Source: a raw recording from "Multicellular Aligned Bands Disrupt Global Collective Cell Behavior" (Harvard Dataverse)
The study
The authors confine primary pig aortic valve interstitial cells to microcontact-printed circular collagen islands, nominally 400 µm across, on polyacrylamide gels of about 20 kPa, and examine collective cell behaviour.

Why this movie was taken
It is one of several 24 h time-lapses of untreated islands, made to follow the same cells more closely than the separate daily-imaging and calcium-depletion experiments. No stimulus is recorded; culture age at the start is unknown, and cell type is inferred from the paper. Grey is phase contrast. Red is the authors' overlay, inferred to be propidium iodide (dead-cell nuclei), applied at the start according to the paper. Red brightness is uncalibrated and changes across the whole experiment, so fading does not show recovery or clearance. Single panel, 50 frames, no printed clock or scale; 30 min per frame (about 24.5 h total) and about 1 µm per pixel are inferred. The crop follows the island; any black margins are outside the camera field. Grey was normalised to each frame's median; abrupt whole-frame focus or shading changes are artefacts.

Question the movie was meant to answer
How do the shape, orientation, position and survival of cells confined to a circular island behave over about a day, and does this differ between regions of the island?

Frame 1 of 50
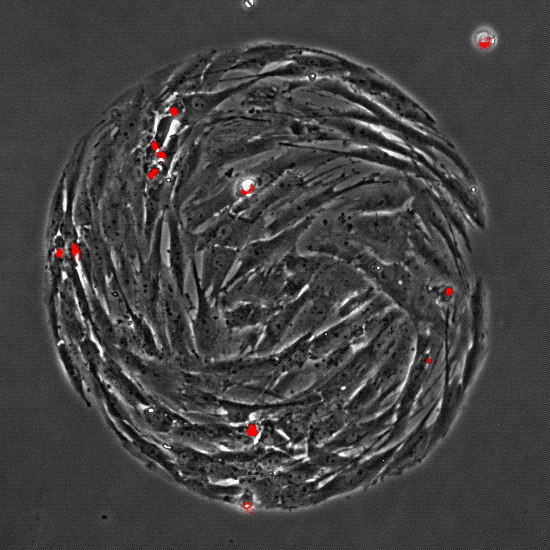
Valve interstitial cells, the fibroblast-like cells that maintain the aortic valve's matrix, have filled this collagen island and stop at its border because the surrounding gel offers them little to hold. They grip collagen through integrins and pull on it with actomyosin stress fibres, while cadherin junctions can pass tension between neighbours. In other circular islands, spindle-shaped cells line up with one another and with the edge [PMC8767198], although rat embryonic fibroblasts that have stopped moving can turn radial at the boundary [PMC8478414]. The movie asks whether shape, alignment, position and survival follow such regional differences over a day.

The sheet is already confluent and organised. Rim cells are slender and run nearly parallel to the border, within about 10 degrees on average, while many interior cells are broader and flatter, and their long axes turn inward in a swirl. That pattern may record earlier collective rotation or simply packing; one frame cannot tell.

About ten propidium iodide-positive sites, presumably dead cells with leaky membranes, lie on the island. Most are in its outer half, including a cluster of four beside bright gaps where the sheet looks disrupted; one rounded, positive cell sits nearer the centre. These deaths precede filming, so their causes are unknown, and the sample is too small to establish a regional bias.

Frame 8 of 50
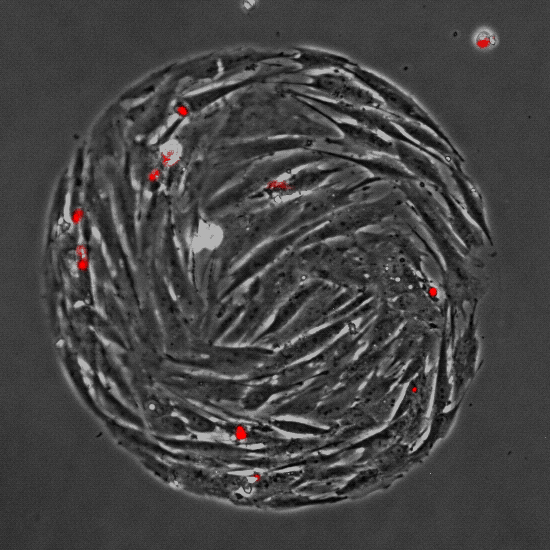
The cells are still crawling within the full sheet, and the motion looks like local sliding rather than a steady whole-island rotation. The dead nuclei serve as rough tracers. Over about 3.5 h one at the left rim shifts clockwise by nearly a tenth of the island's diameter while its inner neighbour hardly moves, which suggests shear between adjacent cell rows. A lower-right nucleus also goes clockwise, then nearly stops; the rounded dead cell inside the sheet moves out and partly back, though it may be only loosely attached.

Cells are probably dividing too. Two bright, rounded cells appear briefly in the lower island around 1 h and are gone by 2 h, one of them paired. Another rounds up left of centre by about 3 h and is lobed now, without propidium iodide, which favours mitosis over death.

Many interior cells now look narrower and more parallel, so the swirl persists. No clear new deaths appear.

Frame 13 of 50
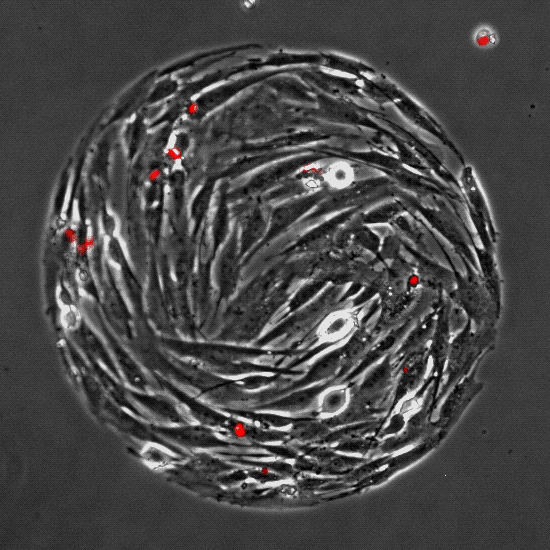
Cell rounding has become frequent, and division is the best explanation for much of it. The lobed cell left of centre gives way within about an hour to two slim, parallel cells, which supports the earlier reading of mitosis. A rounded cell in the upper right also resolves into an elongated pair within 30 min. In mitosis, cells disassemble most focal adhesions and stiffen their actomyosin cortex. One interior cell shows such a change gradually, shrinking over an hour from a spindle into an oval along its neighbours' axis.

About six bright, rounded or contracting cells are now visible, at the rim and inside, so no region clearly dominates. They carry no propidium iodide, and no new positive sites appear, although some could still be detaching or dying early.

The two left-rim dead nuclei have converged, the outer one reversing to counterclockwise, while an inner one farther up moves clockwise. Local sliding still fits better than rotation, and the swirl persists despite the divisions.

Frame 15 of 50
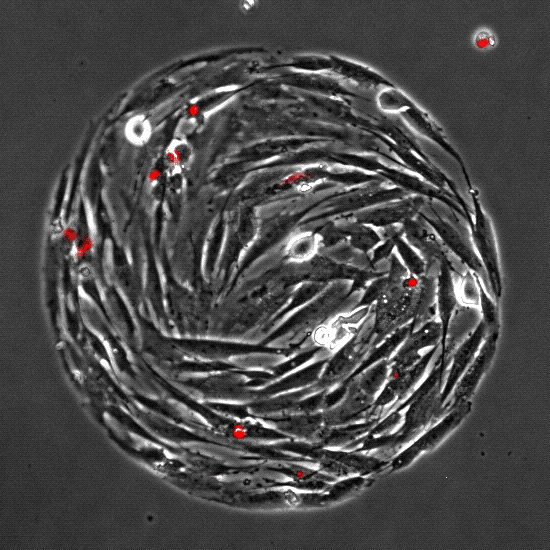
Division is continuing across the sheet, now seen directly at both the rim and inside. The oval cell in the lower interior splits into two touching rounded daughters within 30 min, and the lower-left rim cell also becomes a bright pair. Both pairs have flattened back in 30 min later, probably as the daughters rebuild focal adhesions and respread among aligned neighbours.

Four other cells are now rounded or contracted: in the upper left, near the centre, and at the upper-right and right rim. The large bright cell just below centre rounded further, then became irregular, with a small sphere beside an angular body. That could be messy division or blebbing as it detaches; without propidium iodide, death is not established.

A small positive fragment near the bottom travels counterclockwise by about 8% of the island's diameter in an hour, while another inside the lower right drifts slightly clockwise and the left-rim pair barely moves. Local sliding still fits. Cells also fill a notch in the right rim.

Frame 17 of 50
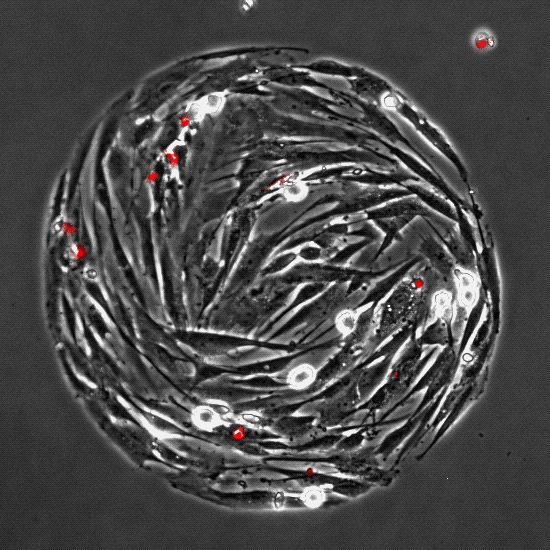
Division peaks so far, with about nine bright, rounded cells or pairs spread from rim to interior, so no region clearly dominates. The central cell splits within 30 min; by an hour both daughters are slim ovals along their neighbours' axis. The right-rim cell also becomes a rounded pair, and its inner neighbour rounds and then turns bilobed, probably dividing next. The upper-left cell becomes lobed, then disappears among spread cells. New rounding appears in the lower interior, at the bottom rim and beside the faint dead nucleus above centre.

The irregular cell below centre compacts into a sphere with a tail. One daughter may have spread while the other stays round, but blebbing remains possible. No propidium iodide appears in it, nor any clear new positive site.

The left-rim dead nuclei separate again, the outer going clockwise and the inner counterclockwise. Upper-left and bottom tracers drift slightly counterclockwise, so local shear still fits better than uniform rotation, and the swirl survives the divisions.

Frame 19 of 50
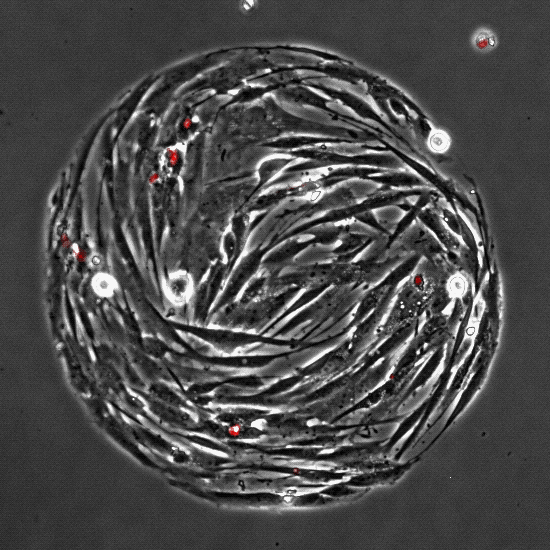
The wave of division is subsiding as daughter cells rebuild adhesions and spread: about nine rounded cells or pairs fall to four within an hour. Two lower-interior cells divide within 30 min, one into slim ovals along its neighbours' axis, the other into two bright spheres that flatten by the next time point. The bottom-rim and above-centre cells also flatten. The sphere with a tail below centre disappears without propidium iodide, making respreading more likely than death, though detachment is possible.

New cells round up near the left rim, left of centre and at the upper-right rim, probably entering mitosis. The upper-right one leaves a notch in the border, suggesting a rim cell pulled in its elongated end. One right-side cell stays round, perhaps an unspread daughter.

The outer left-rim dead nucleus reverses to counterclockwise and the bottom fragment to clockwise, which again fits back-and-forth local sliding. The swirl persists, with no clear new deaths.

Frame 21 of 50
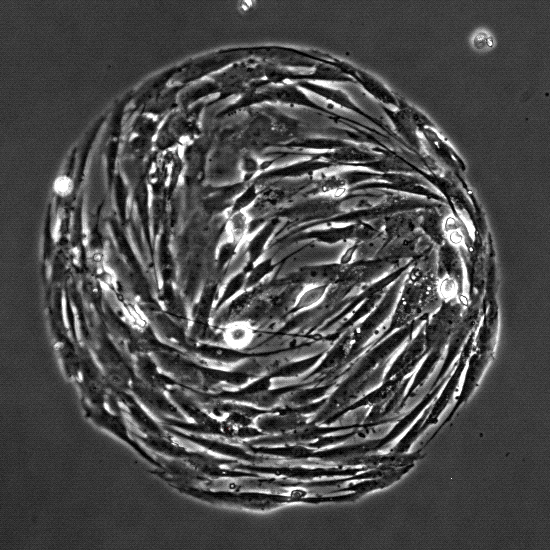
Division surges again, so my reading that the wave was subsiding was premature: it was a short lull. About eight cells or pairs are rounded 30 min in, and six or seven are rounded or swollen now. The left-of-centre cell splits into slim ovals along its neighbours' axis. The upper-right rim cell becomes a pair that flattens along the border within another 30 min, partly filling its notch. An arched cell above centre becomes two spheres and flattens equally fast, and a right-side cell divides. Near the centre, one sphere appears and gives way within 30 min to slim dark ovals along the swirl, probably its daughters.

Below centre, a long spindle collapses into a sphere within 30 min. The thin thread spanning its former length is probably retraction fibres, still anchored to collagen. In other cultured cells, such fibres help orient the spindle and guide daughters as they respread [PMC7614879], which could help preserve the swirl here.

Propidium iodide has faded everywhere, including the off-island dead cell, so its absence no longer argues against death and tracers are lost. The persistently round right-side cell remains unresolved.

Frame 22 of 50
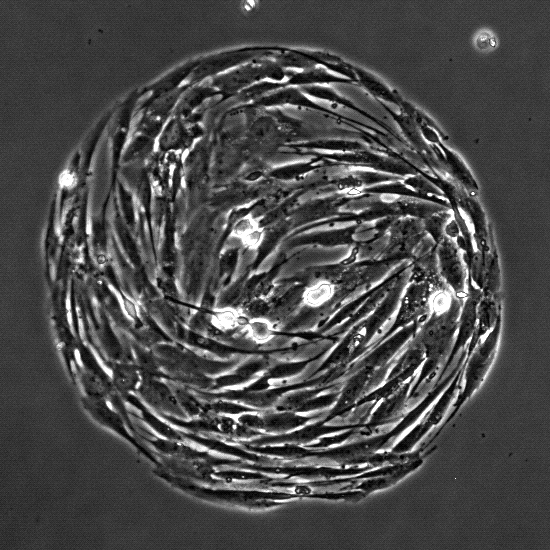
The cell below centre completes division along the line of its presumed retraction fibres, supporting the earlier idea that these fibres guide daughters. Within 30 min its sphere becomes two rounded cells joined by a narrow waist with a small body in it, probably the cytokinetic bridge or a bleb. Processes already extend outward along the former thread, so the daughters appear to be respreading along the mother's axis.

Not every division keeps this order. Near the centre, the swollen cell becomes two rounded daughters lying across their neighbours' long axes, so any alignment there must come from respreading and crowding. To its lower right, a lens-shaped spindle contracts into a bright bilobed body, keeping its axis, probably in or near cytokinesis.

The right-rim pair flattens back into the sheet. The persistently round cell below it stays round and moves slightly inward, while the left-rim cell shrinks without visible daughters; detachment or death remains possible for both. The swirl persists.

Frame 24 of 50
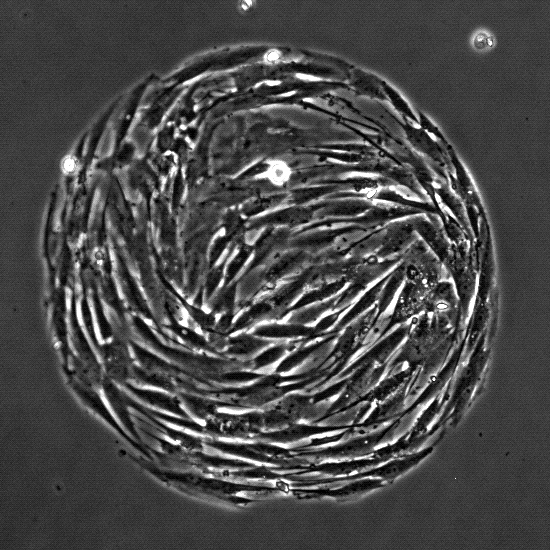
The dividing cells are returning to the aligned sheet as their daughters re-form adhesions and elongate. The two central daughters, which lay across their neighbours' long axes, become slim ovals parallel to them within 30 to 60 min, supporting the idea that respreading and crowding can restore order. Below centre, the daughters spread along the presumed retraction fibres; the right one is already a spindle within 30 min. The bilobed cell shrinks to one small bright body, then disappears among spread cells, so respreading is likely but its daughters cannot be identified.

The persistently round right-side cell flattens into the sheet, arguing against death. The left-rim cell stays round and shifts clockwise along the border. It has outlasted the other roundings, so mitotic arrest, dying or detachment is possible.

New cells round at the top rim and above centre, probably entering mitosis. Only three are bright now, perhaps another lull. A bottom-rim particle moves clockwise while an inner-left one barely shifts, so local sliding still fits and the swirl persists.

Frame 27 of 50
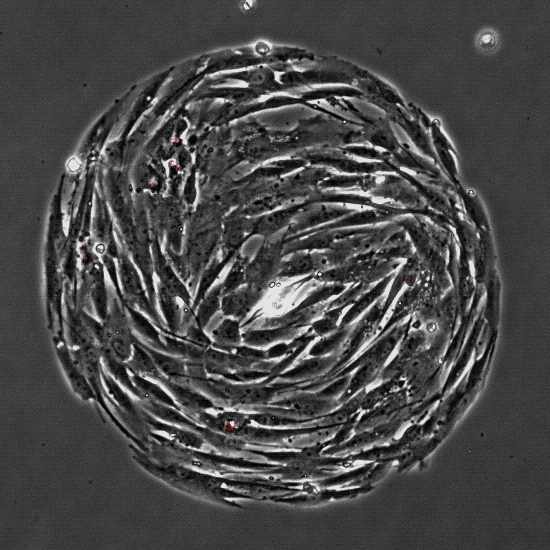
A cell just below centre contracts abruptly, and its neighbours stay in place, so this looks like one cell pulling in rather than the sheet opening. A spindle lying along the swirl is replaced within 30 min by a thick, bright body, with thin dark strands converging at both ends. Actomyosin probably drew the cell body inward as it let go of collagen, leaving stretched processes or retraction fibres; mitotic rounding and contraction before detachment would both begin this way.

Division stays in its lull. The cell above centre flattens back without identifiable daughters, while the left- and top-rim cells remain round and perch at the border, perhaps arrested or detaching. Elsewhere, rim cells' ends leave new notches.

Propidium iodide reappears abruptly at about seven familiar dead sites and in the off-island cell, so this is mostly not new death, and the tracers return. One faint site just inside the border, beside the round left-rim cell, has no match where the stain was last seen 3 h earlier. A nuclear fragment carried clockwise along the rim or a newly dead cell would look the same. The round rim cells themselves show no stain, modestly favouring intact membranes. The swirl persists.

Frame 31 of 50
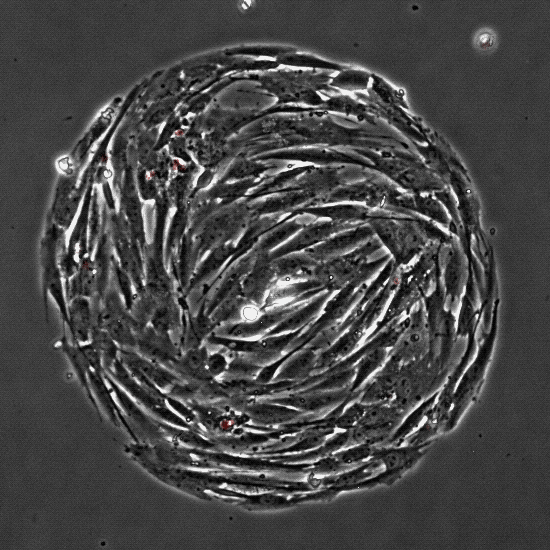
The contracting cell just below centre is probably dividing. It becomes rounded within 30 min, trailing wavy processes at both ends; their slackness suggests tension was lost as adhesions released. By 1 h it is a cluster of bright lobes, and 30 min later two bodies lie along the original axis. The right one then flattens into a spindle while the left stays round, joined by a thin strand, perhaps a cytokinetic bridge. The lobes look like blebs, common when daughters re-form their cortex, so partial death of the round body remains possible.

A ringed, rounded cell also appears in the lower left and is gone within an hour, too briefly to identify. The top-rim cell vanishes within 30 min, by respreading or detaching, while the left-rim cell remains and turns irregular, favouring slow detachment or death.

The left-rim dead nucleus drifts counterclockwise as the bottom one barely moves, consistent with local sliding. The swirl persists, with no clear new propidium iodide-positive cell.

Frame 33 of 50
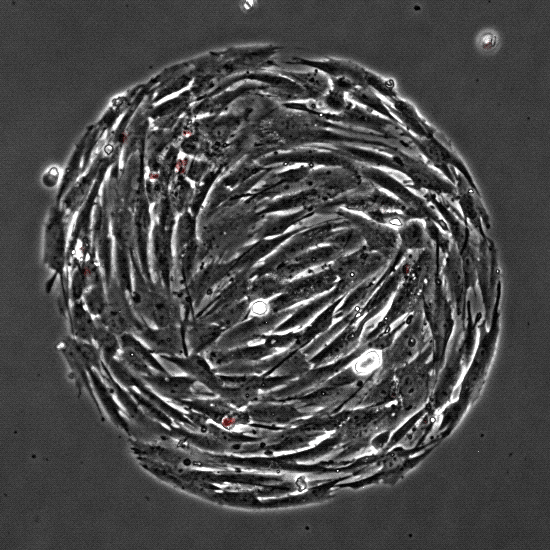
Division is resuming at a low level, again both near the rim and inside. A broad oval cell at the upper right rounds into a bright, two-part body within 30 min, then flattens by the next time point, leaving dark, spread bodies among bright edges. A fast division fits best, though I cannot pick out the daughters. In the lower right, a spindle contracts into a lens, then a bright oval along its neighbours' axis, probably in mitosis with the spindle already oriented by its former shape.

The round daughter below centre puts out short processes at 30 min but remains a sphere at 1 h. It is respreading far later than its sister, so blebbing or early death stays possible, though it shows no propidium iodide. The left-rim cell moves outward beyond the border, supporting detachment.

The upper left-rim dead nucleus slides clockwise by about 6% of the island's diameter, while the right-side one shifts counterclockwise and outward and the bottom one stays put. Local sliding still fits, and the swirl persists.

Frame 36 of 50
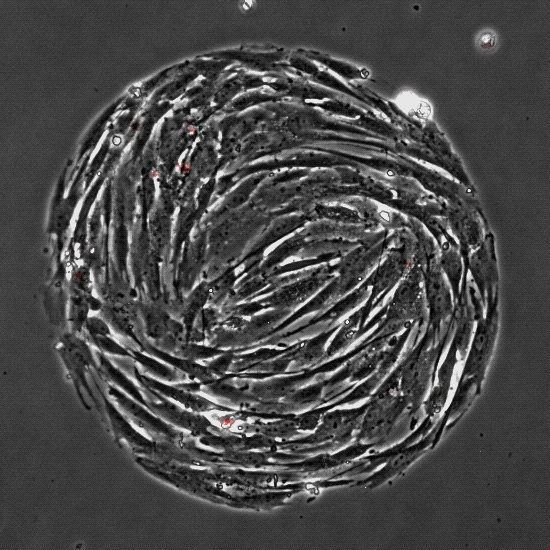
The late daughter below centre finally leaves its rounded state, but whether it rejoined the sheet is unclear. It stays spherical for another hour, edging away from its sister, then within 30 min gives way to a small patch of dark granules among aligned cells. Fast flattening could do this, but a clumped patch is also what a collapsed cell, or one being taken up by a neighbour, would leave. It shows no propidium iodide, though the weak stain now makes that a poor test. The lower-right oval cell becomes lobed and flattened within 30 min, then merges into slender neighbours, as expected after mitosis. Two cells near the upper rim round and are nearly flat again 30 min later; one leaves two small ovals end to end along the rim, probably its daughters.

The left-rim cell disappears after its outward drift, making detachment most likely. A large, bright, two-lobed body without propidium iodide then appears, fully formed, outside the upper-right border and stays. Nothing bulged there 30 min before, so a resettled floater is more likely than a rim cell being shed.

Upper-left tracers slide clockwise while an upper-right rim particle and one at the bottom go counterclockwise and the bottom dead nucleus stays put, again local sliding. The swirl persists.

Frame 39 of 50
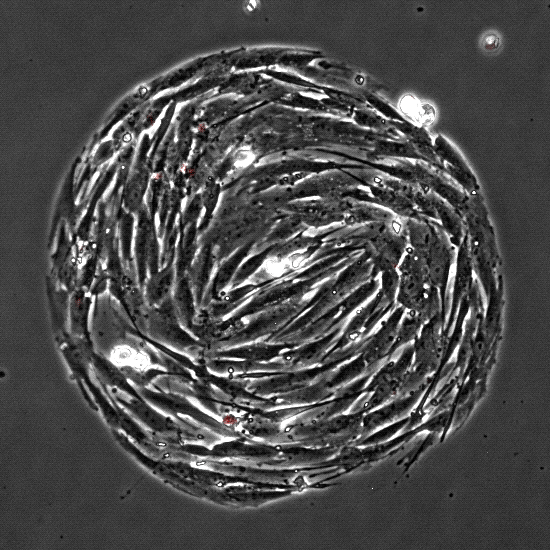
Division is picking up again: three cells away from the rim enter mitosis almost together. The lower-left spindle contracts to a lens, rounds within another 30 min, then becomes a bright, two-lobed body, probably daughters in cytokinesis. The central spindle follows the same course slightly later, with tapered ends holding its axis, and its two bodies lie along its neighbours, again fitting oriented division. Above centre, a cell rounds into an oval and is already lower and irregular 30 min later, though its daughters cannot be identified.

Beside the lower-left cell, a smooth space resembling the bare gel opens as it rounds, probably because released adhesions let tensed neighbours pull apart; a very thinly spread cell could look similar. At the lower-right rim, slender cell ends now jut past the border.

The left-rim dead nucleus slides counterclockwise by about 6% of the island's diameter while upper-left ones drift clockwise, so local sliding still fits. The swirl persists, no clear new deaths appear, and the bright body outside the upper-right border stays attached.

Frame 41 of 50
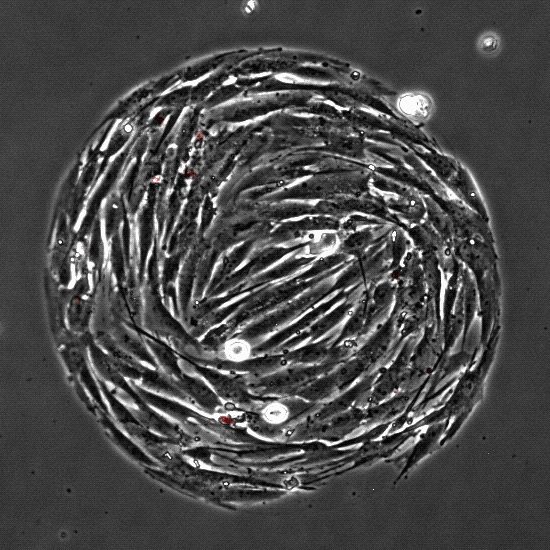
The three dividing cells have rejoined the sheet while a new pair rounds up, so division is continuing rather than pausing. The lower-left daughters lower and put out a process within 30 min and blend into slender neighbours by 1 h. The smooth space beside them is largely covered by then, as expected if respreading cells re-cover collagen. The above-centre cell is no longer distinguishable by 30 min. The central pair appears about a tenth of the island's diameter farther along its neighbours' axis, then flattens in place; daughters sliding along that track or a separate division could explain the jump.

Two spread cells, one near the swirl's inner bend and one beside the bottom dead nucleus, become spheres within the last 30 min. Both lack propidium iodide and are probably in mitosis; a dark central bar in the lower one could be its chromosome plate.

At the lower-right rim, a notch deepens beside a projecting cell end, suggesting local retraction. Dead nuclei shift only slightly, in opposing directions, and the swirl persists.

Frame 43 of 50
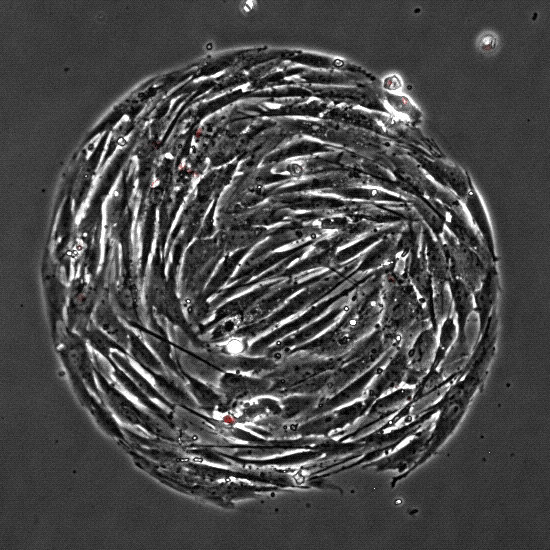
Two more rounded cells probably divide and return to the sheet. The sphere beside the bottom dead nucleus stretches into a bright, lobed body within 30 min, then collapses to a low, arched patch as adhesions probably re-form. It elongates along the dark bar I called a possible chromosome plate; because daughters separate across a plate, that reading is doubtful unless the spindle rotated. Near the left rim, a cell appears as a rounded pair aligned with its neighbours and blends into them by the next time point. The inner-bend sphere stays round for another hour, so it may be delayed in mitosis or detaching.

Outside the upper-right border, the bright body flattens irregularly, then separates into a spread part and a small round one. Each now carries a compact propidium iodide-positive spot, although the body showed no such nuclear spot before. The round one has probably lost membrane integrity and died. The spread part looks adherent, so it may be a living cell carrying or engulfing a dead fragment. The body's origin is unknown, so this need not be the death of an island cell.

One upper-left dead nucleus slides counterclockwise by about 5% of the island's diameter while its neighbours barely move, again local sliding. The lower-right notch and the swirl persist.

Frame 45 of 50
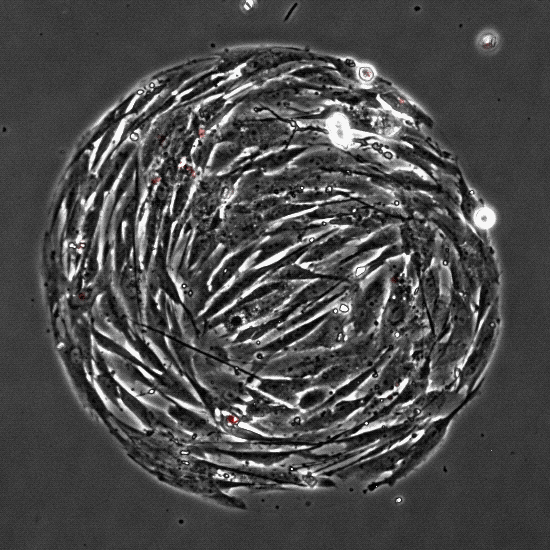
A spindle cell in the upper-right interior has abruptly let go of much of its collagen contact. Within the last 30 min it collapses into a bright oval, leaving branched, beaded threads along its former length, probably retraction fibres or stretched processes. Mitotic rounding fits, but the oval lies across its neighbours' axis and the threads are unusually ragged, so contraction before detachment is possible.

A rim cell on the right probably rounds too, although a resettled floater would look similar. The inner-bend sphere, round for about 2 h, disappears without visible daughters, so respreading or detachment remains open. The arched cell by the bottom dead nucleus blends into the sheet.

Outside the upper-right border, the spread part now joins the rim while its small round companion moves counterclockwise by about 6% of the island's diameter. Both keep a compact propidium iodide-positive spot, so the round one is probably a loosely attached dead cell and the spread one may carry a dead fragment. A granular, negative mass appears just inside them, perhaps another piece of the same body. At the lower right, cell ends narrow the notch. Dead nuclei barely move, so sliding is limited in their neighbourhoods, and the swirl persists.

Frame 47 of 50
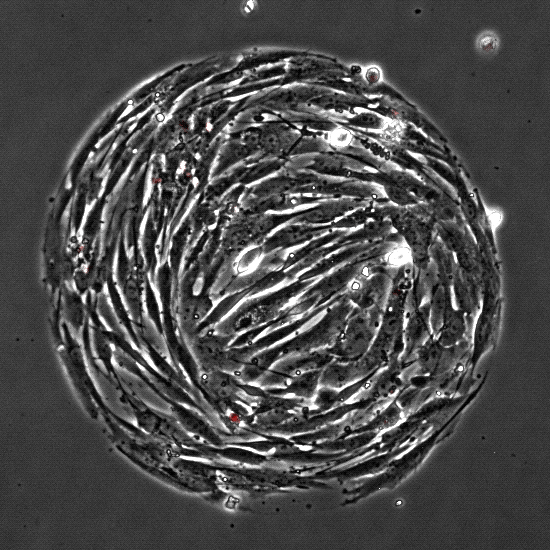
Cells are still entering mitosis inside the sheet, and their former shape largely sets how they round. Left of centre, a spindle cell swells to a lens within 30 min and becomes a bright-edged oval by 1 h, keeping its neighbours' axis. Near the swirl's right-hand bend, another cell collapses to a bright oval within the last 30 min.

The upper-right cell compacts and turns from lying across its threads toward lying along them, while the threads stay in place. Retraction fibres pulling on the cortex could reorient it this way, favouring mitosis over my detachment alternative, but no daughters appear yet. At the right rim, the sphere becomes a dark spread body with a bright lobe outside; division with one daughter respreading fits, as does a floater landing.

A bottom-rim cell end retracts while the lower-right one slides clockwise into its notch. The lower left-rim dead nucleus moves clockwise by about 6% of the island's diameter toward its nearly still neighbour, again local sliding. The swirl persists, with no clear new deaths.

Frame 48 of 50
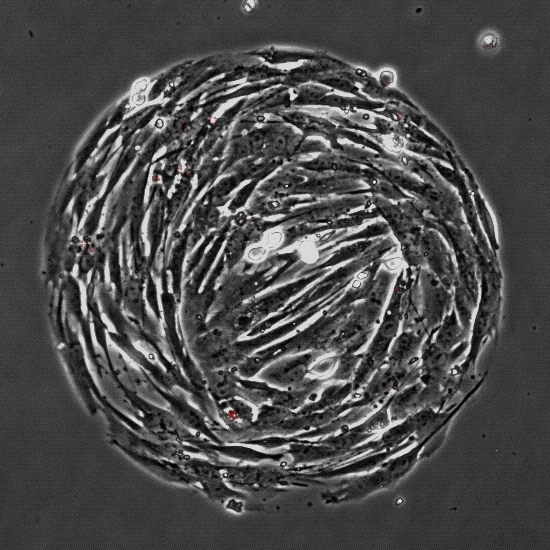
Division surges again near the end of the movie, and the sheet reabsorbs daughters as quickly as it produces them. The left-of-centre oval splits within 30 min into two touching rounded cells along its former long axis, again fitting shape-guided spindle orientation. Just to its right, a spindle cell collapses into a bright sphere with a tapered process still reaching left, and a lower-interior cell contracts to a lens along its neighbours' axis, so both are probably entering mitosis.

The upper-right cell gives way to two low, elongated bodies roughly along its former threads, which are mostly gone. That favours division with respreading along retraction fibres over detachment. The right-bend cell flattens without identifiable daughters.

A bright pair appears at the upper-left rim, where a dividing cell or landed floaters would look alike, while the right-rim lobe flattens into the border. The lower left-rim dead nucleus again slides clockwise beside its neighbour. The swirl persists, with no clear new deaths.

